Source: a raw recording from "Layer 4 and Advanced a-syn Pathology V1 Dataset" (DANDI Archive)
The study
Alpha-synuclein preformed fibrils, which seed Lewy-like aggregates, were injected into mouse primary visual cortex (V1), and neuronal calcium was imaged there in living mice months later. The files do not state each mouse's injection, so this mouse may have had fibrils or be a control.

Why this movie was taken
It is one of many recordings collected to follow layer 4 activity 3-6 months after injection; this is a spontaneous activity run at 5 months, and no stimulus is stated. Nobody chose it for what it shows, and it may be uneventful. Two-photon imaging in a Scnn1a-Cre:GCaMP8s mouse; GCaMP8s, mainly in layer 4 excitatory neurons, brightens when they fire and does not label aggregates. Left: fluorescence, fixed contrast. Right: same field, rise above each pixel's 30th percentile in this clip (dF/F, black 0% to white +115%); fine speckle is noise, embossed edges are tissue motion. The clip covers 0 to 59.6 s of an excerpt (raw frames 1544-2143 of 3000), 150 frames, four raw frames (10 Hz) averaged in each, so fast events are blurred. Frames were rigidly aligned (largest shift 8 px) and smoothed; bleaching was not corrected. Scale not recorded; the view may be rotated or mirrored.

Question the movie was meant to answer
What spontaneous calcium activity, if any, do the labelled neurons show in this minute, where and when, and does any of it coincide between cells?

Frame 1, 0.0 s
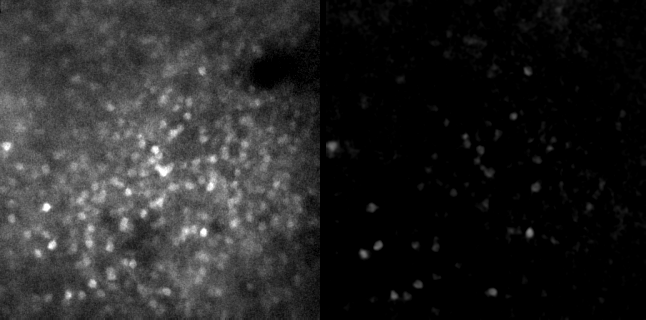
These are layer 4 excitatory neurons of mouse primary visual cortex, densely packed small cells that receive thalamic input, excite one another and pass activity mainly to layer 2/3, while local inhibitory cells, unlabelled here, restrain them. When a neuron spikes, calcium enters through voltage-gated channels and binds GCaMP8s, so its soma brightens quickly, then dims as pumps and buffers clear the calcium. With no stated stimulus, firing would come from recurrent, thalamic and behavioural-state input. The run asks which cells fire and whether they fire together; fibrils, if this mouse received them, might alter that, but aggregates are unlabelled.

The network is already modestly active, or recovering from activity just before the clip. Scores of labelled somata crowd a broad band of the field, and about two dozen, scattered between silent neighbours, sit above their own low baseline, most well under the top of the dF/F scale. Resting brightness alone is a poor guide, since it also reflects expression level and focus. One frame cannot separate rising from decaying calcium, nor prove synchrony, and a slight focus offset could lift some of the weaker cells. The unlabelled gap near one edge is probably a blood vessel or its shadow.

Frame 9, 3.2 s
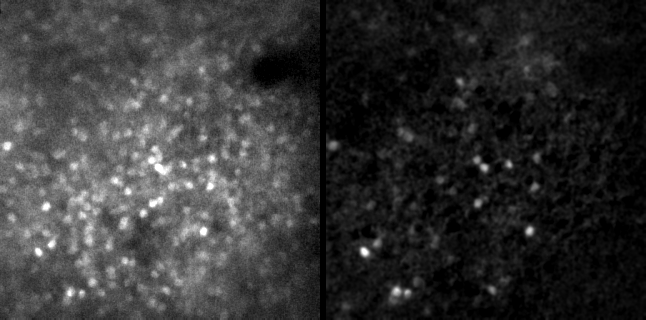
The neurons fire first in a staggered sequence and then in a loose cluster, though still only a small minority takes part. Between about 1.2 and 2.0 s, three well-separated cells brighten: one in the central cluster, one near the lower edge, and one at lower right that was already weakly raised. The central cell has faded by 2.8 s and the lower-edge cell dims by 3.2 s, while the third stays bright, probably through continued spiking. At 2.0-2.4 s seven or eight scattered cells rise within 0.8 s of each other, including central cells, one of a pair at the lower left and two neighbours near the lower edge; the second cell of the lower-left pair follows by 2.8 s. The plane is steady then, so these are probably real onsets. Shared thalamic or recurrent drive would fit, but chance overlap is not excluded.

At 3.2 s the tissue between somata brightens diffusely, some somata darken, and blurred cells appear in the upper field while others vanish. This looks mostly like a small depth shift of the brain, perhaps as the mouse moves. A real neuropil rise with arousal could be mixed in, so cells that appear only now are not secure firing events.

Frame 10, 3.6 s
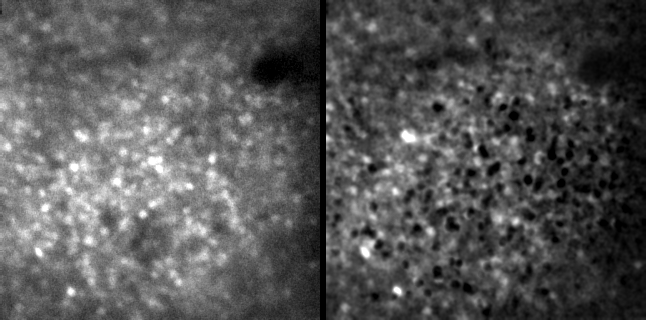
The brain has probably moved sharply in depth, so this 0.4 s says more about the animal than about the circuit. Dozens of resting somata become dark holes while the tissue between them rises across the field, as expected when the imaging plane slides off cell bodies onto neuropil and other cells. A population burst would instead brighten the somata in place. Mice often shift the brain this way when they move or brace, and the arousal that accompanies movement could add real calcium in axons and dendrites, but the two cannot be separated here.

The active cells at the lower left and near the lower edge remain bright despite the shift, so their calcium is probably still high. The lower-right cell disappears, which need not mean it stopped firing. A bright pair left of centre, faint before, may be firing or newly in focus.

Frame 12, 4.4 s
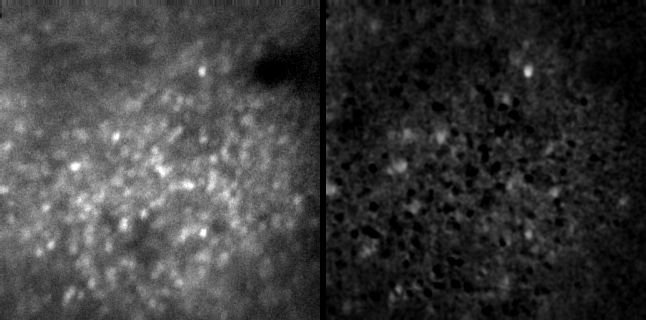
The brain's movement peaks at 4.0 s, and by 4.4 s it has eased without returning the same cells to focus. At the peak the somata smear and the tissue between them brightens further, most on the left. By 4.4 s that diffuse signal has collapsed, yet cell outlines are still smeared and many resting somata are missing as dark holes, so the tissue is probably still moving. So fast a fall across the whole field fits moving tissue better than calcium clearance alone, although an arousal-driven neuropil rise at the peak cannot be excluded.

One compact soma now stands out in the upper field beside the probable vessel, where a cell was only weakly raised at the start of the clip. It may be firing, but focus could also have changed its brightness. The lower-left and lower-edge cells have lost their strong signal, and the pair left of centre leaves only a faint patch. Decay and loss of focus look alike here, so none of this shows cells switching on or off together.

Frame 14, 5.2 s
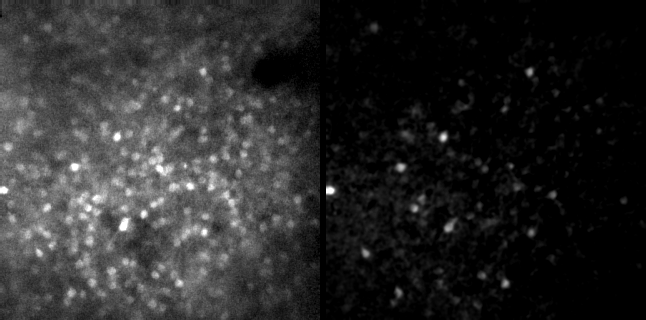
The brain has settled back to nearly its earlier depth, so the sparse firing becomes readable again. Resting somata return partly at 4.8 s and almost fully by 5.2 s, when most dark holes and the diffuse signal are gone. That joint reversal strengthens the motion reading, though a weak haze on the left could be residual neuropil calcium.

About a dozen scattered neurons remain above baseline among many silent neighbours. The far-left cell is strongest at both times, probably from recent or continued spiking. One cell left of centre dims from 4.8 to 5.2 s while another just above it stays bright. The lower-left and lower-edge cells reappear at 4.8 s and then dim, so their loss at 4.4 s was probably at least partly defocus. The cell beside the vessel stays raised in the recovered plane, which favours real firing. Several cells are active together after the movement, perhaps through arousal, but their onsets were hidden, so synchrony remains unproven.

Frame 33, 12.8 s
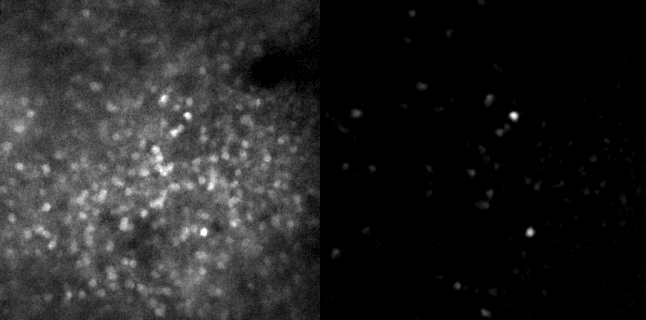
The network quiets after the movement, and activity narrows to a few neurons. The post-movement cells fade together: the far-left cell, the two left of centre and the lower-left cell drop by 6.4 s and are nearly gone by 7.6 s, along with the haze on the left. Calcium clearance after spiking stops, perhaps as arousal wanes, would fit.

Three distant neurons then carry the activity. One in the upper centre emerges at 6.8-7.2 s, one lower right, already weakly raised, strengthens by 8.4 s, and a weaker one toward the left edge is up from 6.8 s. The first two climb to a peak near 11-12 s and remain bright through 12.8 s, while the third fades slowly, all far longer than one brief GCaMP8s transient, so they are probably spiking repeatedly. Their activity overlaps, but a few slow cells could overlap by chance. A small central cell, raised on and off since 4.8 s, is active again at 7.6-8.8 s and fades by 9.6 s, and a right-edge cell raised from 6.4 s has faded by the end.

By 12.8 s several weak cells appear, mostly centrally and in the upper field, as others blur or vanish. Slow focal drift may explain these, and could contribute to the sustained signals.

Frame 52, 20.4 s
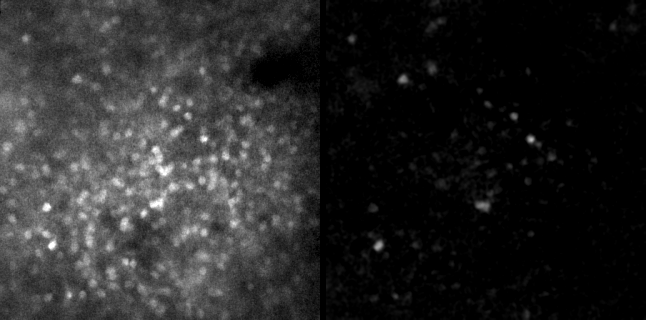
Firing passes from one sparse set of neurons to another, with no population burst. The sustained pair fades: both cells have weakened by 14.0 s, and the lower-right one is nearly silent by 16.8 s, as expected when spiking stops and calcium is cleared. The upper-centre cell lingers weakly and is slightly stronger again at 20.4 s, perhaps from renewed spikes.

A lower-left neuron and one just beyond the upper-centre cell then take over almost together. The latter is faintly up by 15.2 s, but the main rises come 0.4 s apart, the lower-left cell at 15.6 s and its distant partner at 16.0 s. Both stay raised through 20.4 s, suggesting repeated spiking. Shared input could start two such cells together, though a single pair can also coincide by chance. A left-of-centre cell joins near 17.2 s and fades, another in the upper left climbs from 19.2 s, and a central cluster brightens only by 20.0-20.4 s.

The whole field also lifts diffusely at 14.0 and 18.0 s, subsiding between. This could be arousal-linked neuropil calcium, but small brain shifts accompany both, so motion may contribute. Other upper-field cells appearing by 20.4 s may likewise be focus changes.

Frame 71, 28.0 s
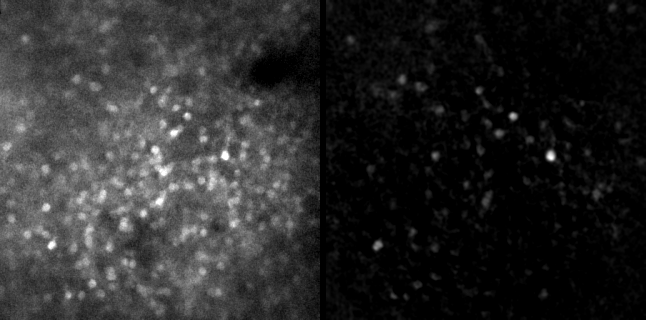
Firing stays sparse and runs as a relay, with neighbouring and distant cells starting a few tenths of a second to more than a second apart. The central cluster is silent again by 21.6 s. The lower-left cell strengthens at 21.2 s, the upper-centre cell at 21.6 s, and its close neighbour together with a left-of-centre cell at 22.0-22.4 s. A cell farther up then flares abruptly at 24.4 s, one left of centre follows at 25.2-25.6 s when the first is already declining, and a third rises more weakly at 25.6 s. The first two have dimmed by 26.8 s, as expected for short bursts followed by calcium clearance. Onsets spread over 1.2 s argue against one synchronous trigger, and so few cells could overlap by chance.

A neuron right of centre, briefly raised at 24.4-25.2 s, climbs in steps from 25.6 to 27.2 s and stays high to 28.0 s, probably adding calcium through repeated spikes, while the neighbouring cell that dominated at 20.4 s stays active to about 26.8 s and then nearly fades.

The whole field lifts most at 22.0 s and more weakly at 24.0-24.4 s. Neuropil calcium or motion could explain this; neither lift brings a burst of somata.

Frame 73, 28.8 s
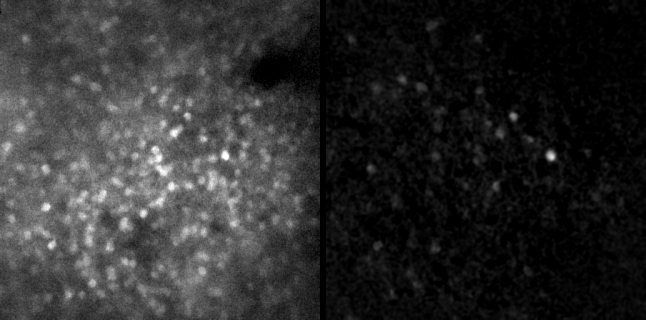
Activity narrows further, with the neuron right of centre still firing most strongly. Its calcium has stopped climbing: it drops by about a third at 28.4 s and partly recovers at 28.8 s, staying below its 28.0 s level. Continued but slower spiking against calcium clearance would fit, though the dip coincides with a darker whole field and need not mean a pause.

The lower-left cell instead fades steadily through all three times, as expected when spiking stops and GCaMP8s releases its calcium. The upper-centre cell holds at 28.4 s and then weakens, so these two cells and the one right of centre follow separate time courses rather than a shared shut-off.

By 28.8 s a small central cell is faintly up while many other weak cells, including those near the lower edge, blur or vanish and a slight haze returns on the left. A small focal shift probably explains much of this, so the new cell is not a secure onset.

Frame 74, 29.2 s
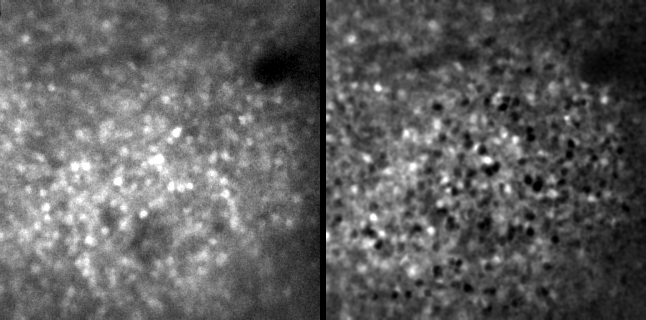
The brain has probably shifted sharply in depth again, within 0.4 s, much as it did around 3.6-4.0 s, so this is not a population burst. Scores of resting somata become dark holes while different cell bodies appear among them and the tissue between brightens, most on the left. Synchronous firing would instead brighten the established somata in place. The dark vessel profile near the edge also becomes more compact and sharply bounded, and a dark streak emerges across the upper field, both of which fit a new optical plane. The haze and blurring at 28.8 s may have been the start of this shift.

The mouse probably moved or braced, and accompanying arousal could add real neuropil calcium, but the two cannot be separated here. The neuron right of centre, the strongest a moment ago, is lost from view. GCaMP8s can decay quickly, but defocus is likelier when its neighbours vanish too. The newly bright cells are not secure onsets.

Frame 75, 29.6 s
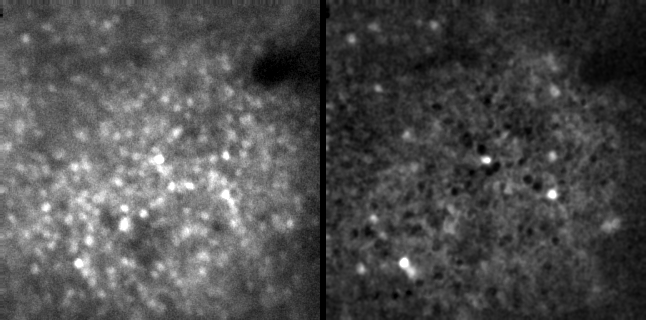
The brain is returning toward its earlier depth within 0.4 s, and a few strongly active neurons stand out as it does. The diffuse rise collapses across the field, most of the extra bright cells fade, and many resting somata return, though residual dark holes show that recovery is incomplete. As after the first movement, so fast and widespread a reversal fits moving tissue better than calcium clearance alone.

A cell near the lower edge at the left now brightens strongly, with a weaker close neighbour, and another brightens right of centre. Both strong cells rise well above the resting cells returning around them, so they probably hold high calcium from recent spiking. They could share movement- or arousal-related input, but the shift hid their onsets, so synchrony remains unproven. A central cell bright at both times is less secure, because the dark profiles beside it suggest displacement. Faint upper-field cells may also reflect incomplete refocusing.

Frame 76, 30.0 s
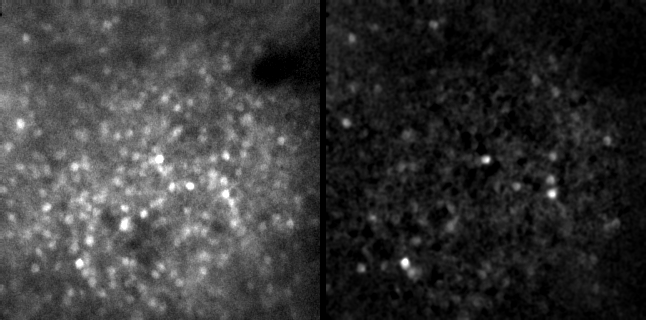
The brain has settled only partly by 30.0 s, leaving a sparse set of bright neurons rather than a population event. The diffuse rise has fallen much further and many dark holes have filled in, but some remain, mainly around the centre. The cell near the lower edge at the left and the one right of centre stay bright through the change, so their calcium is probably still high from recent spiking. The close neighbour of the lower-edge cell dims faster. The central cell also stays bright, but the dark profiles beside it suggest that displacement, rather than firing, may explain it.

A far-left cell now brightens, along with weaker ones near the right edge, in the centre and just above the right-of-centre cell. Some may be firing, perhaps with movement-linked arousal, but cells belonging to the offset plane would also look brighter than their own resting level. Their near-joint appearance is therefore not evidence of shared drive.

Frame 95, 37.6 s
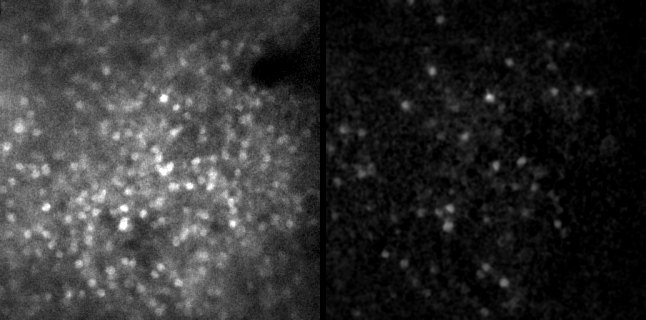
The network falls back to sparse firing after the movement, then several neurons activate close together around 34 s. The brain is displaced again at 30.4 s and settles by about 31.2 s. The far-left and central cells fade as it settles, so displacement probably explains them. The lower-left cell and the one right of centre fade in steps, still visible at 31.2 s and only faint by 33.6 s, as expected when spiking stops and calcium is cleared.

A close neighbour of the central cell rises at 31.6-32.0 s, then stays weakly raised. Left of centre, one neuron is up from about 31 s and the cell beside it from 33.6 s; both persist to 37.6 s, probably through repeated low-rate spiking. At 34.0-34.4 s five to eight cells rise within 0.8 s: strongest is one beside the vessel, with others far left, left of centre, in the upper field and lower right. The plane is steady, so most are probably real onsets, and a diffuse lift at the same time could be neuropil calcium from shared drive. Chance is not excluded, and the vessel-side cell then decays over about 2 s. An upper-centre cell steps up at 36.0-36.4 s, while a far-left group raised from 34.0 s weakens.

By 37.6 s a faint haze and scattered upper-field cells remain, so small focal drift or neuropil calcium may contribute.

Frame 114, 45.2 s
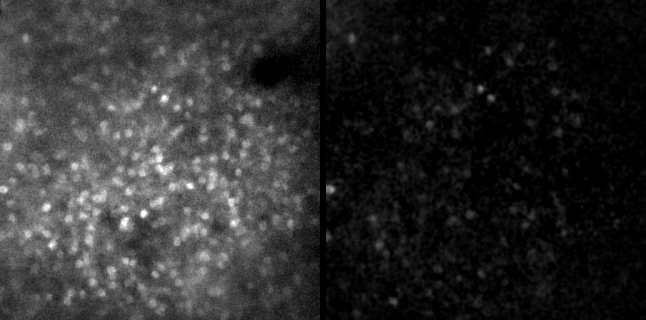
The network swaps one weak set of neurons for another, and two brief partial depth shifts blur the handover. The two neurons left of centre and the upper-centre cell dim by 40.0 s, and the left-of-centre pair is lost by 41.6 s, consistent with spiking stopping and calcium clearing. A close neighbour of the upper-centre cell brightens abruptly at 40.8 s and peaks by 41.2 s. Both remain raised through 45.2 s, after the field has settled, so repeated firing is likely.

Two cells farther up, faintly raised at 41.6 s, climb over about a second to 42.8 s, alongside a weaker central cell and one right of centre. They began to climb before the plane moved and stay raised at 43.6 s, when the haze has cleared, so firing is likely for the upper two; they are nearly gone by 45.2 s. Brief shared drive could explain their parallel course. The central cell, bright mainly at 42.8 s amid dark holes and haze, is less secure. A second lift with dark holes comes at 44.0 s and fades by 45.2 s; both may include arousal-linked neuropil calcium. A left-edge cell, up from 44.4 s, is still bright at 45.2 s and may be firing or newly displaced into view.

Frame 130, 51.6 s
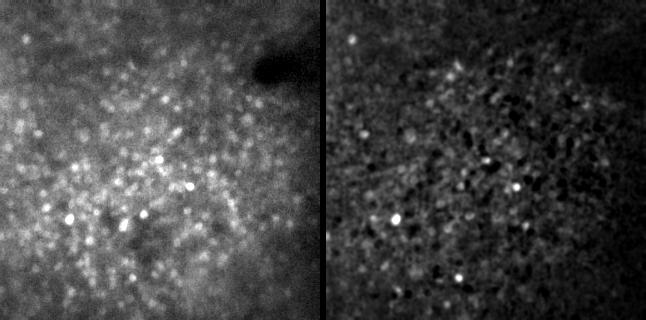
The network falls almost silent and then gives its clearest single-cell response of recent seconds, a lower-left neuron that probably fires a sustained burst. The left-edge cell and the upper-centre pair fade unevenly from 46.4 s, one of the pair lingering, and by 48.4 s only a few weak cells remain, including a small one right of centre. Two adjacent cells below centre then become active; the upper rises from 48.4 s, peaks at 49.2-49.6 s and is gone by 50.4 s. The lower-left neuron is up by 48.8 s, jumps at 50.0 s and is still high at 51.6 s. A cell left of upper centre also rises from 49.2 s to a plateau at 49.6-50.4 s. Such loosely grouped onsets are no tighter than chance would give, and their differing courses argue against a uniform burst.

At 51.6 s diffuse brightening and dark holes, densest on the vessel side, indicate another depth shift, perhaps with arousal. The lower-left neuron rose before it, so its firing is secure. The lower-edge and right-of-centre cells were only weakly raised before the shift, so their jump in brightness is less so.

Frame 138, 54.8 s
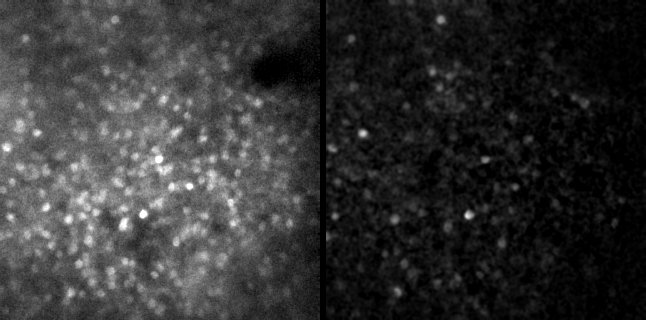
The brain returns partway toward its earlier depth by 52.0 s, and the neurons then fire in a staggered relay rather than a burst. The right-of-centre cell stays bright as many dark holes fill, so it was probably firing. It then fades unevenly, while the lower-edge cell drops faster. The lower-left neuron is strong through 52.4 s, weakens from 52.8 s and has lost about half its signal by 54.0 s, as expected when its spiking stops and calcium clears.

A second cell near the lower edge, farther left, is bright from 52.0 s and peaks around 52.8-53.2 s. A central cell peaks at 53.2 s, and one below centre, distinct from the earlier adjacent pair, jumps within 0.4 s to 53.6 s and stays high through 54.8 s. A far-left cell climbs to 53.2 s and then holds, probably by repeated spikes, and one far up emerges last. Shared arousal could raise excitability after the movement, but these offset peaks argue against one synchronous trigger. A brief partial depth shift with a field-wide lift at 53.2 s probably inflates that moment, most of all for the central cell.

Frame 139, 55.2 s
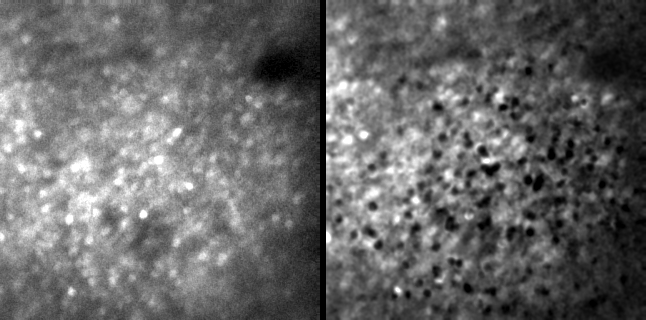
The brain has probably shifted sharply in depth again within 0.4 s, so this is not a population burst. Dozens of resting somata become dark holes while the tissue between them brightens, most on the left, and other blurred cells appear. A dark streak across the upper field also returns, as at 29.2 s, which suggests that the tissue moves along a similar path each time, probably when the mouse moves or braces. Arousal could add real neuropil calcium, but it cannot be separated here.

Of the cells active just before, the far-left neuron and the one near the lower edge stay bright, so their calcium is probably still high. The strong cell below centre shrinks to a partial crescent in dF/F but remains bright in raw fluorescence, so displacement explains its drop better than an end to spiking. The central cell survives as a sliver between dark patches and is unreadable. The bright neighbour beside the far-left cell is not a secure onset.

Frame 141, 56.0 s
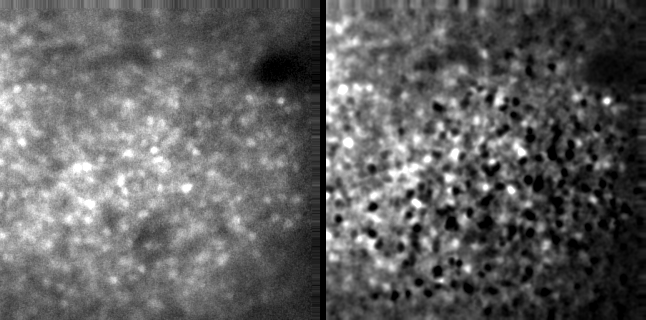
The brain has probably stayed displaced and moved further, passing through at least two planes in 0.8 s and sliding sideways as well, rather than starting back within 0.4 s as it did after 29.2 s. At 55.6 s many new somata come sharply into view between the dark holes; by 56.0 s that set has largely been replaced, outlines blur and the holes remain widespread, densest on the vessel side. Neurons firing together would keep their positions and fade gradually, so this turnover fits moving tissue better than a burst. Arousal-linked neuropil calcium could still contribute to the persistent haze on the left.

The lower-edge cell, already dim, and the strong cell below centre remain visible in raw fluorescence at 55.6 s, then vanish together by 56.0 s. Loss from the plane is likelier than a shared end to firing. Of the far-left pair, the neuron that had been firing before the shift is also lost by 56.0 s. The one that stays bright is its neighbour, which came into view only with the displacement, so its brightness says little about calcium. A cell beside the vessel is bright at both later times, but firing and displacement look alike there.

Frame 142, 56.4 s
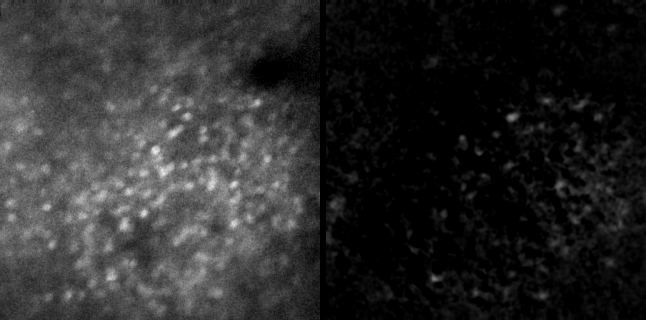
The brain swings back toward its earlier depth within 0.4 s, but it is probably still moving. The resting somata reappear in their earlier arrangement, yet they are smeared, and the vessel profile broadens toward its earlier shape. The diffuse rise collapses everywhere, and most of the field, especially the left, now sits at or below its own low baseline. So broad a drop, neuropil included, is too abrupt for calcium clearance alone. Blur within the averaged frame and a slight overshoot could both dim the cells, so this is not good evidence that the network was suddenly silenced.

None of the neurons active before the shift stands out strongly. The cell below centre and the lower-edge cell had over a second to clear calcium and may have stopped firing while out of view, but the general dimming and smear could also hide them. The bright far-left neighbour seen during the shift is gone too, as expected for a cell that displacement had brought into view. A few faint crescents, including one in the upper field and one near the lower edge, and a weak haze on the vessel side probably reflect residual displacement rather than new firing.

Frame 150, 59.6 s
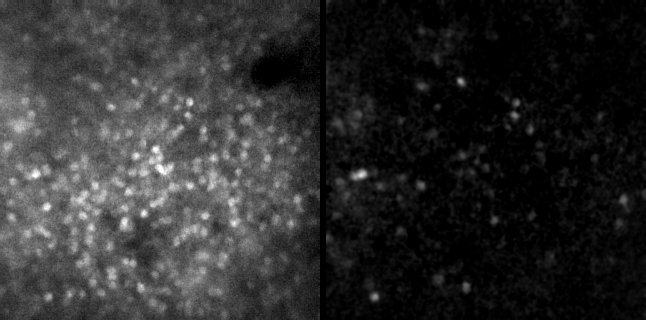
The brain shifts once more, with dark holes and diffuse brightening returning across the field at 56.8 s, and then settles, largely clearing by 58.0 s. The recovered plane holds scattered active neurons: an adjacent far-left pair, the cell beside it toward the centre, one at the left edge, one near the lower edge and one near the right edge. They come up in steps while the plane settles: one of the pair at 56.8 s, the cell beside it peaking at 57.2 s, and the other pair member, the left-edge and the lower-edge cells by 57.6 s. The pair stays high to 59.6 s, probably through repeated spiking, and the lower-edge cell fades slowly, while the cell beside the pair and the left-edge cell fade faster, as expected when spiking stops and calcium clears. Movement-linked arousal may have driven them within about a second, but the residual shift leaves their true onsets uncertain.

New cells then join separately: one in the upper field by 58.4 s, and an upper-centre pair and another lower-edge cell by 59.2 s. Over the whole minute, firing is sparse and mostly staggered; a few onsets cluster, but no secure population burst appears. Nothing here reveals whether this mouse received fibrils.

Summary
Layer 4 excitatory neurons receive thalamic input, excite one another and are held in check by inhibitory cells. When they spike, calcium entry brightens GCaMP8s, and clearance dims it. Here a small, changing minority was active among many quiet neighbours. About two dozen cells were above baseline at 0 s, mostly weakly. Seven or eight scattered cells rose together at 2.0-2.4 s, and a few cells stayed high from about 7 to 13 s. Other sets then took over, including a lower-left cell at 15.6-28.0 s, a loose group at 34.0-34.4 s, another lower-left cell at 48.8-54.0 s and a staggered relay at 52.0-54.8 s.

The brain probably shifted in depth at about 3.2-5.2, 29.2-30.8 and 55.2-57.6 s, and more briefly or partly at 42.8, 44.0, 51.6 and 53.2 s, swapping resting somata for dark holes while the tissue between them brightened. Axial shifts of several microns occur in head-fixed, behaving mice (PMC7318612). Movement-related arousal may have added real calcium. By 59.6 s the network was again sparsely active, with a far-left pair strongest.

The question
The movie answers this partly. It clearly shows sparse spontaneous activity: single somata brighten in a stable plane and fade on their own time courses, as at 7-17, 15.6-28.8 and 48.8-51.2 s. Active cells are scattered, and the set keeps changing.

Coincidence is less certain. Onsets cluster most at 2.0-2.4 s and 34.0-34.4 s, both in a steady plane. Randomly shifting each cell's onsets gave a cluster as large in about 1-15% of trials for 2.4 s and about 1-35% for 34.0 s at the usual thresholds, while with the strictest threshold the 34.0 s group vanishes; so the first is suggestive and the second weak. Other apparent groupings, such as 24.4-25.6 and 48.4-50.4 s, are staggered and no tighter than chance. Several cells are bright after movements (29.6-30.0 and 57.6-58.0 s), but displacement obscures their onsets. No secure population burst appears, and nothing reveals a fibril effect.

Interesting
1. Neurons in the upper-centre group recur. A cell bright at 7-13 s strengthens again near 21.6 and 26-28 s and appears active once more at 59.2-59.6 s beside a partner, and close neighbours rise in between. This could reflect shared input or local recurrent coupling. Confidence is low to moderate, since cell identity across shifts is uncertain. Registered traces from the full recording, compared with time-shuffled controls, would test it.

2. Some neurons hold high calcium for several seconds, although GCaMP8s follows single spikes within milliseconds (PMC10060165). Repeated spiking is likely (moderate confidence), although slow clearance or focal drift could contribute. Spike inference with a second, calcium-independent fluorophore, or targeted electrical recording, would separate these.

3. Large displacements resemble one another: the planes reached at 3.6, 29.2 and 55.2-55.6 s look more like each other than like the resting plane, with the vessel profile sharpening and an upper-field dark streak, and different cells are bright afterward. The mouse probably makes a repeated movement, with arousal perhaps recruiting variable cells. Confidence is fairly high for displacement and low for recruitment, since excitatory cells of mouse V1, layer 4 included, responded little to running in darkness in other work (PMC5030095). Treadmill, face and pupil video with fast volumetric imaging would test both.

